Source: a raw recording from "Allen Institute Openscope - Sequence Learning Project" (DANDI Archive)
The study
Head-fixed mice on a running wheel passively watch three 2 s greyscale natural movie clips (A, B, C) while two-photon imaging covers four visual cortical areas at two depths each. It asks whether neurons come to predict a trained A-B-C sequence, and whether this is common to several areas.

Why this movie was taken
It is one excerpt of many sessions before, during and after training, not chosen for what it shows. Awake male mouse 695164 (139 days; Cux2-CreERT2;Camk2a-tTA;Ai93) expresses GCaMP6f, brighter when a cell fires, in upper-layer excitatory neurons. Area LM, 181 µm deep, 59 min into its first recorded training session, in random order after 500 A-B-C repeats. Left: fluorescence. Right: dF/F against each pixel's clip median, 0 (black) to +72% (white); steady brightness is hidden there, and speckle is noise. Four raw frames are averaged per frame, about 0.42 s apart, 0-59.32 s; 1.19 µm per pixel. Motion-corrected, smoothed, bleaching uncorrected. Onsets (s): A 4.8, 18.8, 28.8, 36.8, 42.8, 44.8, 48.8, 56.8; B 0.8, 8.8, 20.8, 22.8, 32.8, 52.8; C 6.8, 10.8, 26.8, 30.8, 34.8, 50.8, 54.8; grey 2.8, 12.8-18.8, 24.8, 38.8-42.8, 46.8, 58.8. Running is mostly 16-49 cm/s, slow around 30-36 s and 45-48 s.

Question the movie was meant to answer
Which cells, if any, change in fluorescence, when, and is there any relation to clips, grey screen or running?

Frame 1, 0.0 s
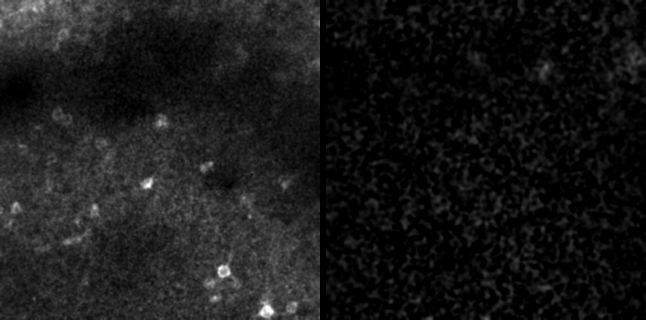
The excitatory neurons here lie in the upper layers of LM, a higher visual area that receives input from primary visual cortex and feeds back to it. When such a neuron fires, calcium enters through voltage-gated channels and binds GCaMP6f, which brightens quickly and then fades over some hundreds of milliseconds. A short burst may therefore fill only one or two of these averaged frames. In mouse visual cortex generally, upper-layer cells fire sparsely, and locomotion can change their gain. The experiment asks whether, after 500 ordered repeats, cells respond to particular clips, to grey, or to running, now that the order is random.

At this moment the population is nearly silent. Roughly a dozen somata stand out by resting fluorescence, some as rings because GCaMP6f is largely kept out of the nucleus, yet even the brightest show no rise above their own median. Bright resting cells may hold more indicator or calcium, so brightness alone does not mean firing. The dark bands are probably shadows of overlying vessels. Only faint, diffuse patches near one edge of the field exceed baseline, perhaps neuropil or out-of-focus cells. The screen is not blank: clip B has been running for 1.2 s, and a second B follows at 0.8 s. This moment of B, then, drives no clear response in the somata in view.

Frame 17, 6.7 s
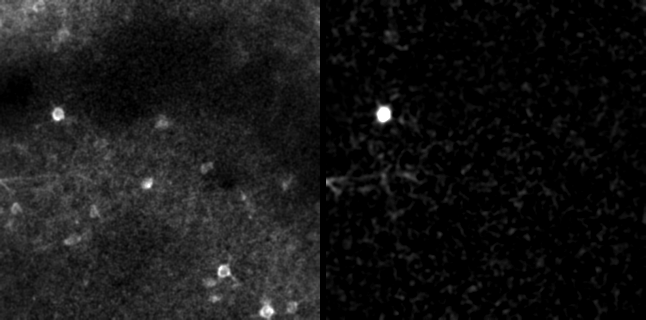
A single upper-layer neuron at the margin of the vessel shadow has fired strongly, probably in a burst. Its soma, barely visible at rest, is now a bright ring around a darker nucleus and exceeds the top of the dF/F scale. It was near baseline at 6.3 s, so calcium entered within the last 0.4 s, late in clip A. Because this averaged frame may reach past the change to C at 6.8 s, an early response to C cannot be excluded. Another neuron, beyond the shadow, fired just before it: it rose at 5.9 s, 1.1 s into A, exceeded the scale at 6.3 s and is now fading.

Fine branching processes across the field from the shadow-margin soma also brighten, probably dendrites carrying calcium. They converge toward the field's edge, so they may belong to an unseen cell.

Earlier, as one B gave way to the next at 0.8 s, a soma elsewhere on the shadow's border saturated and faded by 1.7 s. A cell cut off by the field's edge saturated with it, then again at 2.9 s, as the second B ended. That edge cell may follow late B, and the border soma B's start. Most bright somata stayed flat, consistent with sparse firing.

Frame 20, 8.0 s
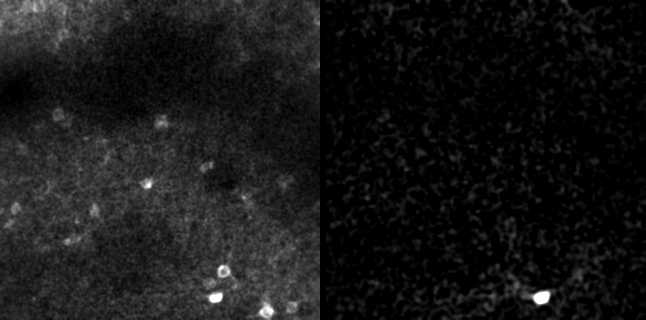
Different upper-layer neurons fire one after another during clip C, each only briefly. The neuron at the shadow's margin has stopped bursting: its soma dims by 7.2 s and is near baseline by 7.6 s, as expected when calcium is cleared and GCaMP6f releases it. The fine processes fade by 7.2 s, before that soma, but their weaker signal would reach the noise sooner anyway.

At 7.2 s, about 0.4 s into C, an elongated soma and a short attached process, probably a dendrite, brighten modestly and are back at baseline by 7.6 s, suggesting a few spikes. By 8.0 s, about 1.2 s into C, a small, previously dim soma fires strongly, exceeding the dF/F scale. The bright ring-shaped cell close by stays flat, so this is one cell's activity rather than tissue movement.

Such staggered firing could follow successive features of the clip, or be spontaneous. The repeat of C at 10.8 s offers a first test.

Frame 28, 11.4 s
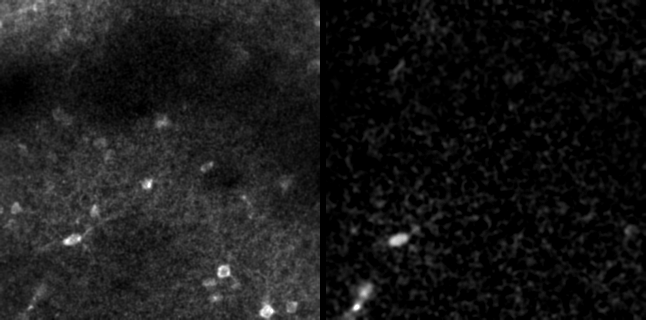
The first repeat of C gives a hint of reproducible firing in one neuron. An elongated soma, with part of an attached thin process, brightens strongly by 11.4 s, about 0.6 s into C. It appears to be the cell that rose modestly 0.4 s into the previous C, though two events could still coincide by chance. The shadow-margin neuron stays flat around this C onset, which weakens the idea that it responded to C. The small soma that fired at 8.0 s decays through 8.4 and 8.8 s to near baseline by 9.7 s; its matching moment, about 12.0 s, is still to come.

B has now engaged the same two cells again. The soma on the shadow's border that saturated as B began at 0.8 s saturates at 8.8 s, just as this B begins, and is back near baseline by 9.7 s. The cell cut off by the field's edge starts to rise at 10.5 s, late in B, and saturates at 10.9 s, as it did when the two earlier B presentations ended; a response to C's onset is therefore unlikely. By 11.4 s it dims while a beaded process beside it brightens, either its dendrite or another neuron's. Running was not slow throughout, so these differences do not point to locomotion.

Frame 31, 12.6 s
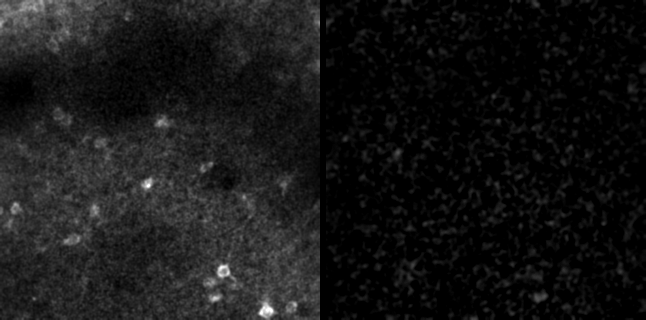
Two upper-layer neurons have now fired in the same order during both presentations of C, which is more suggestive than either cell alone. The elongated soma is already back at baseline by 11.8 s, consistent with a brief burst. As it falls silent, the small soma near the unchanged bright ring-shaped cell rises at 11.8 s, about 1.0 s into C, stays elevated at 12.2 s and is only faint by 12.6 s. It appears to be the cell that fired 1.2 s into the previous C, so its predicted repeat came.

The staggered timing fits cells driven by successive features of the clip, though two presentations still allow coincidence and do not show that either cell prefers C or predicts it.

Near the field's edge, the beaded process is no longer raised by 11.8 s, while the patch beside it fades more slowly, to a trace at 12.2 s. Nearly the whole population is quiet just before grey begins at 12.8 s.

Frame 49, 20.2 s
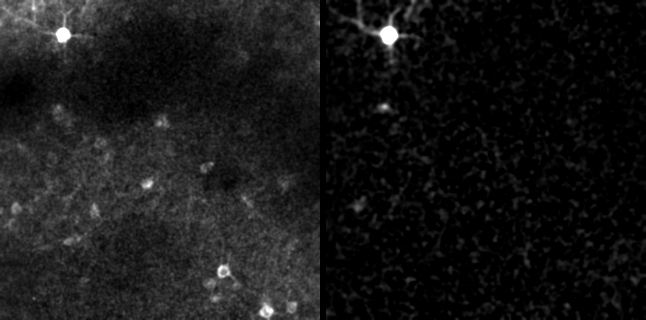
The neuron beyond the vessel shadow that fired 1.1-1.5 s into the first A has burst again, very strongly, in the second. Its soma was inconspicuous at 19.4 s and exceeds the display scale at 19.8 and 20.2 s, about 1.0-1.4 s into A, while several dendrites light up radiating from it. Calcium has therefore risen in the dendrites too, probably as action potentials in a burst spread back and opened voltage-gated channels there. The repeat suggests that mid-A content drives the cell, though two events could coincide. A soma next to it brightens weakly just beforehand, at 19.4 s. A small spot at the rim of the shadow-margin soma also rises at 20.2 s, either that cell starting to fire or a dendrite of the bursting neuron.

The grey period was mostly quiet, but not silent. At 16.4 s, some 3.6 s after the last clip ended, two separate cells fired, one beside the brightest resting soma. The other fired again, more strongly, at 17.2 s, and both were at baseline by 18.9 s. Thin beaded processes also lit up near 18.5 s. With no clip on screen, these events look spontaneous or internally driven, and running was not slow enough here to separate its effect.

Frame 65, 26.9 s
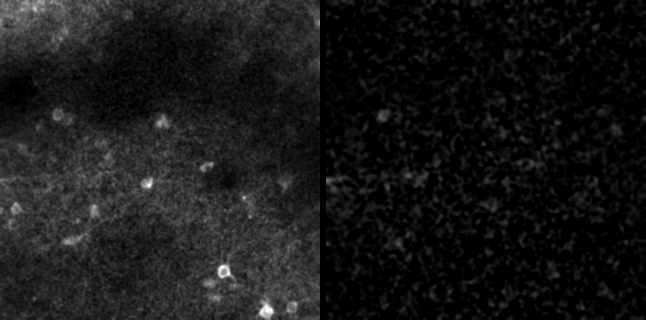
The end of A and the two B presentations that follow recruit a succession of cells. The mid-A neuron's soma and dendrites are back near baseline by 21.5 s, as expected once calcium is cleared. The shadow-margin neuron rises clearly at 20.6-21.0 s, close to the point in A where it first fired; this time B follows instead of C. At 21.0 s, just after B begins, the shadow-border soma that marked the two earlier B onsets brightens strongly, and a brightly resting cell deeper in the field rises weakly with it. When B repeats, the border soma responds only weakly, at 23.1 s, which could reflect adaptation or variability.

The cell cut off by the field's edge saturates at 22.7 s and again at 24.8 s, as each B ends. It has now fired at the end of all five B clips, before B, grey, C, B and grey, so late B content explains it better than grey onset. The brightest resting soma rises modestly at 23.1-23.6 s and is at baseline by 24.8 s, suggesting a short burst.

At 26.9 s, about 0.1 s into C, the shadow-margin soma is faintly raised; a fast onset response or spontaneous spikes are possible. Neither C-associated neuron is raised yet.

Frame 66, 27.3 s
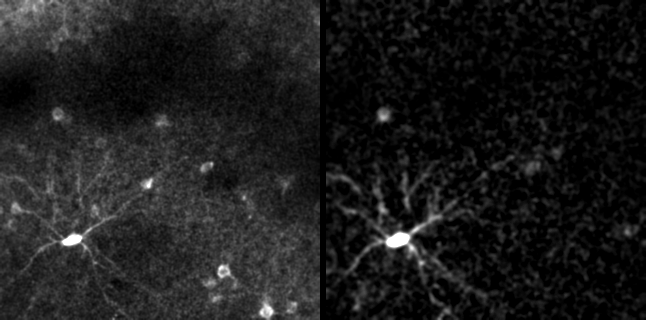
The elongated neuron fires its strongest burst yet, about 0.5 s into C, close to its moments in the two earlier presentations. Its soma goes from near baseline to beyond the dF/F scale within one frame. This time several branching dendrites brighten with it, probably because spikes in the burst spread back and opened calcium channels there. Three rises in three C clips make chance less likely and favour a response to early content of C.

The preceding stimulus was A, then B, and now grey, so the cell does not need the trained B-to-C transition. The larger response after grey could reflect recovery from adaptation, a sharper visual change, or ordinary trial-to-trial variability. Running was not slow in any of the three, so C at 30.8 and 34.8 s, during slow running, will be informative.

The shadow-margin soma strengthens modestly, which favours real firing over tissue movement. It was not raised this way at the C onset at 10.8 s, so it is either responding unreliably to C or firing spontaneously. The small C-associated soma remains quiet, still ahead of its expected time.

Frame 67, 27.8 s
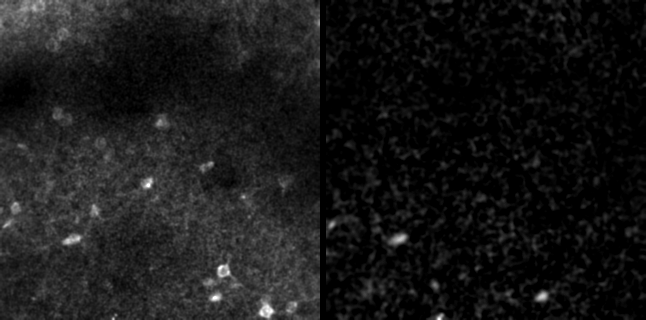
The two C-associated neurons have now fired in the same order in a third presentation of C. The small soma near the unchanged bright ring-shaped cell, quiet at 27.3 s, rises strongly by 27.8 s, about 1.0 s into C and at its expected moment, while the elongated neuron is already decaying. A shared input at C onset is therefore less likely than drive by successive features of the clip. Because C followed grey this time, the small cell does not need the trained B-to-C transition either.

The elongated neuron's soma remains raised, but its dendrites have returned close to baseline. Thin dendrites can clear calcium faster than a soma, though their weaker signal also reaches the noise sooner. The shadow-margin soma is back at baseline, so its activity was brief. Small spots also rise at two field edges, perhaps cut-off cells or processes. One of them was also raised at 11.8 s, the same moment in the previous C, so it may follow C as well.

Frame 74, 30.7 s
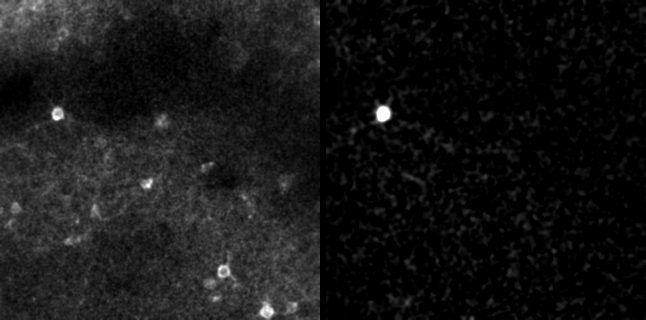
The neuron at the margin of the vessel shadow has burst strongly again, about 1.9 s into A. It was at baseline at 30.3 s, and its ring-shaped soma now exceeds the dF/F scale. It has now fired at almost the same point in all three A clips, at 6.7, 20.6 and 30.7 s, which makes coincidence less likely and favours a response to late A content. Running slows around now but was faster the first two times, so slow running is not required. C followed A at 6.7 and 30.7 s, but B followed at 20.6 s, so the cell does not need an A-to-C transition.

The mid-A neuron, which fired in the first two A clips, stays at baseline throughout this one, so its predicted repeat failed. Lower gain as running slows, or unreliable firing, could explain this; it is not a failure of the whole population, since the shadow-margin neuron still fires.

The elongated C-associated neuron nears baseline by 28.2 s, while the small one stays raised then and is quiet by 28.6 s, preserving their order.

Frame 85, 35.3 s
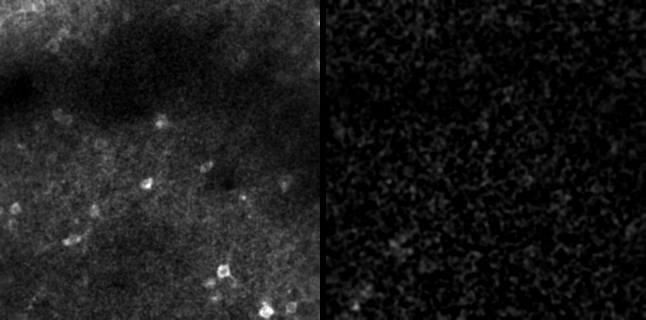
Several clip-locked neurons respond weakly or fail while the mouse runs slowly. In the C from 30.8 s the elongated soma shows only a faint rise at 31.1 s, 0.3 s in, and the small soma near the bright ring-shaped cell stays flat through the whole clip. In the B from 32.8 s the soma that marked the five earlier B onsets does not respond, and the edge cell that follows late B gives its weakest rise yet, at 34.5-34.9 s. In the next C the elongated cell again rises only faintly, at 35.3 s, far below its bursts at 11.4 and 27.3 s. Timing is preserved but size is not, which could reflect lower gain during slow running, adaptation or chance. This C followed B, as the strong one at 10.8 s did, so the trained transition alone does not set the response.

The shadow-margin neuron behaves differently. It falls to a faint trace by 31.6 s, then fires again at 33.2 s, about 0.4 s into B, so it is not confined to A and is not suppressed by slow running. Separate spots at the field's borders fire briefly at 32.4 s, late in C, and at 33.7 s, during B.

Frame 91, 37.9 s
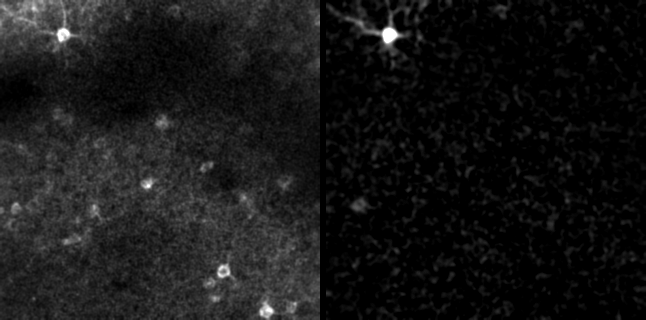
A neuron beyond the vessel shadow fires a strong burst about 1.1 s into A: its soma goes from near baseline at 37.4 s to above the dF/F scale, and several radiating dendrites brighten with it. It appears to be the cell that burst 1.1-1.5 s into A at 5.9 s and 1.0-1.4 s in at 19.8 s. Back-propagating spikes probably carry calcium entry into the dendrites again. Firing at the same moment in three of four A clips supports drive by mid-A content; the one failure came as running slowed, and running has now resumed. The shadow-margin neuron is still quiet, ahead of its late-A moment near 38.7 s.

Earlier, during C, the small soma near the unchanged bright ring-shaped cell began to rise at 35.8 s, exceeded the scale at 36.2 s (1.4 s in) and was only faint by 36.6 s, again after the elongated cell's moment. Its failure in the previous C, when the mouse had almost stopped, and its full response as running picks up, fit a running-related gain change. Adaptation or chance could do the same.

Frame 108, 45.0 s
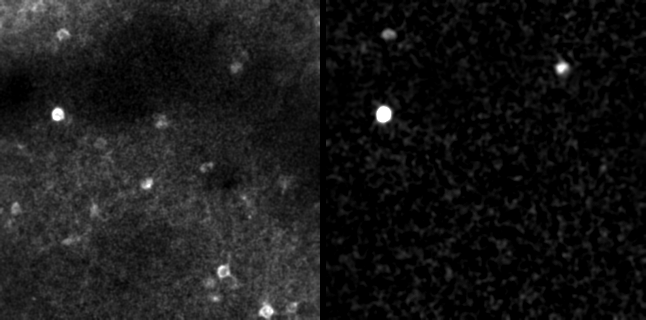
Two neurons follow A in sequence, twice in this interval. The neuron beyond the shadow saturates through 38.7 s and fades to a trace by 39.1 s; the shadow-margin neuron is quiet at 37.9 s, begins faintly at 38.3 s and saturates at 38.7 s, 1.9 s into A. In the next A the first cell rises at 43.8 s, 1.0 s in, and saturates at 44.2-44.6 s with radiating dendrites, and the shadow-margin neuron saturates at 44.6 s, 1.8 s in, and remains so at 45.0 s, just after A restarts. Its bursts late in all five A clips preceded C, B, C, grey and A, so no particular next stimulus is needed and late A content fits better. The mid-A cell has fired in four of the five. A faint patch, perhaps an out-of-focus cell, is also raised in both mid-A frames.

Between 40 and 43 s, in grey without noted slow running, the somata are quiet, so running alone does not drive these cells. Another soma beyond the shadow fires at 45.0 s but was quiet at 39.1 s; its tuning is unknown.

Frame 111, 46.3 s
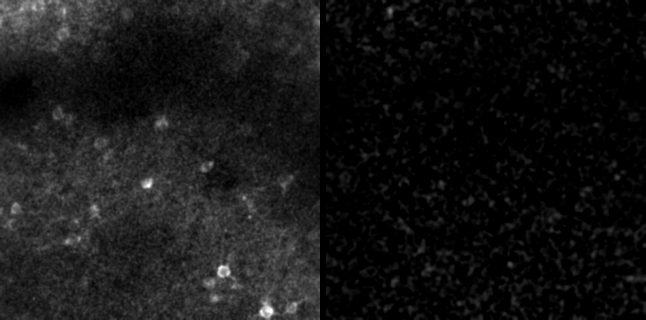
The mid-A neuron beyond the shadow does not repeat its response in this immediate replay of A. Its trace from the previous clip lasts through 45.4 s and has nearly gone by 45.9 s. It stays near baseline at 45.9 and 46.3 s, about 1.1 and 1.5 s into A, spanning the points where it fired before. Its earlier miss, in the A from 28.8 s, also came around slow running, so lower gain may contribute, but adaptation to the immediate repeat or unreliable firing could equally explain this one.

The shadow-margin neuron dims sharply by 45.4 s, leaves only a trace at 45.9 s and is flat at 46.3 s. This decay, without renewed firing, fits calcium left over from late A rather than a sustained response to A's restart; its next late-A moment is still ahead.

The other soma beyond the shadow stays raised at 45.4 s, then nears baseline by 45.9 s. A tiny spot near the field's edge flashes at 45.9 s, apparently the one that flashed during B at 33.7 s, perhaps a process or part of a cell, with no established tuning.

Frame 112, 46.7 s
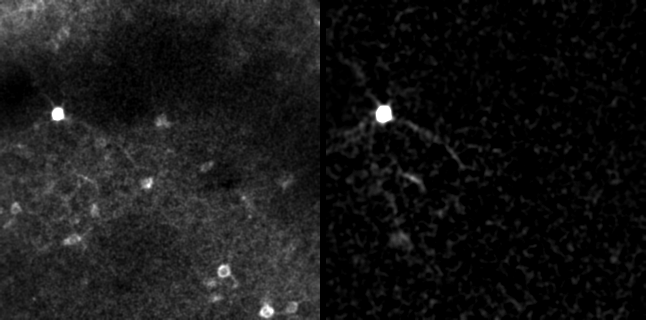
The shadow-margin neuron fires again at its late-A moment, this time in an immediate repeat of A and during slow running. What appears to be its soma goes from baseline at 46.3 s to beyond the dF/F scale 1.9 s into A. This is its sixth burst near the end of A, in six A clips, and the rise begins essentially before grey, so late A content explains it better than clip offset or any particular next clip. Neither slow running nor having just seen A silences it, so whatever suppressed the mid-A neuron moments ago was not a uniform loss of gain across the population.

Several thin dendrites brighten with the soma, one reaching far into the tissue, probably because back-propagating spikes opened calcium channels along them. A brighter short segment and a faint diffuse patch farther away rise too, but have no clear connection to this soma and may belong to other cells.

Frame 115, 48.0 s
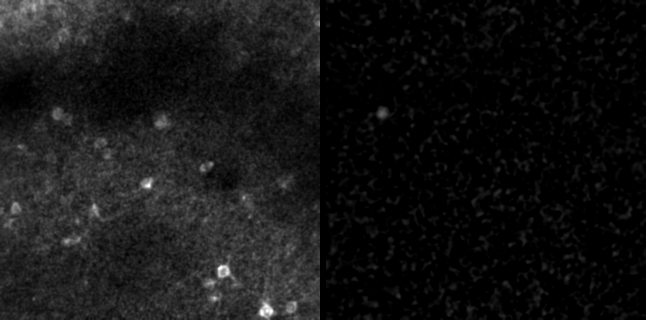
The shadow-margin neuron stops bursting and clears its calcium as grey replaces A. Its soma is still beyond the dF/F scale at 47.1 s, remains strongly raised at 47.5 s and is only faint by 48.0 s, with no second rise. This signal outlasts the cell's first burst, which had already dimmed 0.4 s after its peak, so the neuron probably fired more spikes this time, perhaps a few as the clip ended. The scale hides the peak, so its size cannot be compared.

The dendrites are already near baseline at 47.1 s while the soma is still saturated. Thin branches clear calcium quickly, having much membrane for little volume, though their weaker signal also sinks into noise sooner. The short segment and diffuse patch fade with them, which would fit processes of the same cell but does not prove it.

No other soma fires clearly, so neither grey onset nor slow running recruits the population here. The next late-A test is near 50.7 s.

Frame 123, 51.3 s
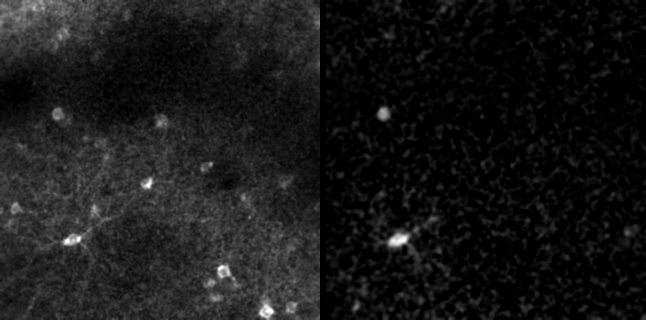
Four upper-layer neurons fire in succession as A gives way to C. A soma beside the mid-A neuron rises first, at 49.6 s, 0.8 s into A; it also rose weakly 0.6 s into A at 19.4 and 37.4 s, so it may prefer slightly earlier content. The mid-A neuron, still quiet then, saturates at 50.1 s, with radiating dendrites probably carrying calcium from back-propagating spikes. It fades as the shadow-margin neuron, already rising at 50.5 s, saturates at 50.9 s, its seventh burst in seven A clips. That frame spans C's onset, but the earlier B, grey and A successors still favour late A content.

At 51.3 s, 0.5 s into C, the elongated neuron saturates, with several long dendrites raised, while the shadow-margin cell decays. The C at 30.8 s also followed A but gave only a faint rise, so the preceding clip alone does not explain that weak response. Recovery of both the mid-A and elongated cells after slow running fits a running-related gain change, but longer gaps since A or C, or ordinary variability, remain possible.

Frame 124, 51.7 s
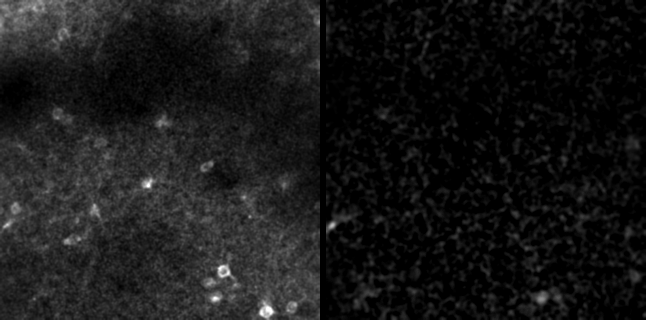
The two C-associated neurons are handing over again. The elongated cell has stopped bursting: its soma and dendrites, strongly raised 0.5 s into C, are back near baseline 0.4 s later, as expected when a brief burst ends and its calcium is cleared. What appears to be the small soma near the unchanged bright ring-shaped cell now rises modestly, about 0.9 s into C, close to its usual onset. The same order has now appeared in five of six C presentations, after A, B or grey, so drive by successive features of C explains it better than a prediction from the trained order. The frame does not show how large this response will become.

The shadow-margin neuron has decayed to a trace without firing again, consistent with calcium left over from late A. A cell or process cut off by the field's edge also brightens, with a faint extension that may be a dendrite. It was raised 1.0 s into C at 11.8 and 27.8 s too, so it probably belongs to the cells that follow this part of C.

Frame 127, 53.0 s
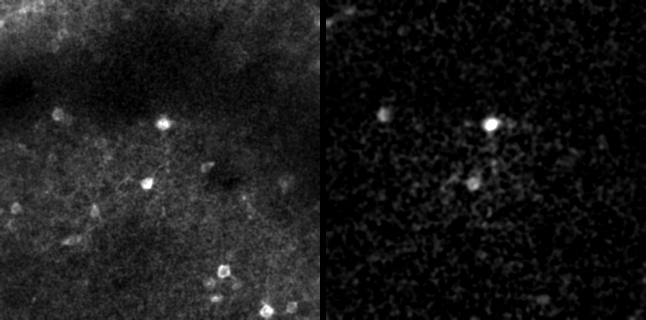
Firing passes from the small C-associated neuron to several other cells as C gives way to B. The small soma near the unchanged bright ring-shaped cell strengthens from its modest rise to beyond the dF/F scale at 52.2 s, 1.4 s into C. It is near baseline by 52.6 s and at most a trace at 53.0 s, so its C-locked burst was complete. The cell at the field's edge was quiet by 52.2 s.

After near silence at 52.6 s, three somata brighten together about 0.2 s into B. The one on the shadow's border that marked earlier B onsets, at 0.8, 8.8, 21.0 and weakly 23.1 s, exceeds the scale; it has now responded in five of six B presentations, missing only the one during slow running at 32.8 s. A quick response to B's opening, whichever stimulus came before, is therefore likely. A brightly resting cell deeper in the field, with a thin dendrite-like process beside it, rises less; it also rose with that cell at 21.0 s. The shadow-margin neuron rises too, as it did early in B at 33.2 s. Other bright somata stay flat, which argues against tissue movement.

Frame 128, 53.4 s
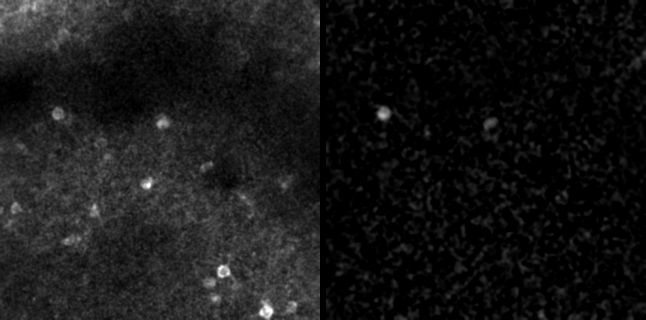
The three neurons that rose together at B's onset now part ways, so they shared a start but not a common course of firing. The B-onset cell on the shadow's border falls from saturation to a weak remnant within one frame, and the brightly resting cell deeper in the field returns to baseline along with its dendrite-like process. Both fit a brief burst followed by calcium clearance. The shadow-margin neuron instead brightens slightly further, now about 0.6 s into B, so it probably fired more spikes, or began firing only late in the previous averaged frame.

The first cell's fast, brief course resembles its responses at the earlier B onsets, so it probably follows the clip's opening. The shadow-margin neuron, whose strongest and most regular firing is late in A, also fired 0.4 s into B at 33.2 s but not early in the four B clips before that, so early B seems a second, less reliable stimulus for it. The rest of the population is quiet.

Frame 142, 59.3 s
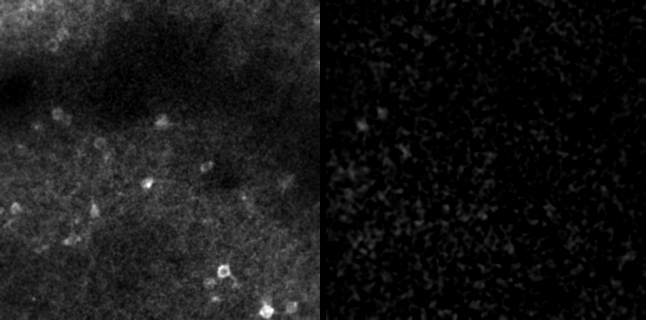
All the main clip-locked neurons fire once more. As the last B ends, the edge cell saturates at 54.7-55.1 s, its seventh burst at the end of seven B clips. In C the elongated cell rises modestly at 55.1 s, 0.3 s in, and the small soma beside the unchanged bright ring-shaped cell exceeds the scale at 56.0 s (1.2 s in), fading by 57.2 s; it has responded in six of seven C presentations. The beaded process near the field's edge that brightened early in C at 11.4 s does so again at 55.5 s. The B-onset cell and the shadow-margin neuron had both fallen quiet by 53.9 s.

In the last A the mid-A neuron saturates at 58.1 s, 1.3 s in, with radiating dendrites, its sixth response in eight A clips. The shadow-margin neuron begins at 58.5 s and saturates at 58.9 s, as grey starts: it has fired at the end of all eight A clips.

At 59.3 s, in grey, only faint traces remain near the shadow, one of them the shadow-margin soma clearing its calcium. Overall, sparse, clip-timed firing is clear, and failures of several cells cluster in slow running; no learned prediction is shown.

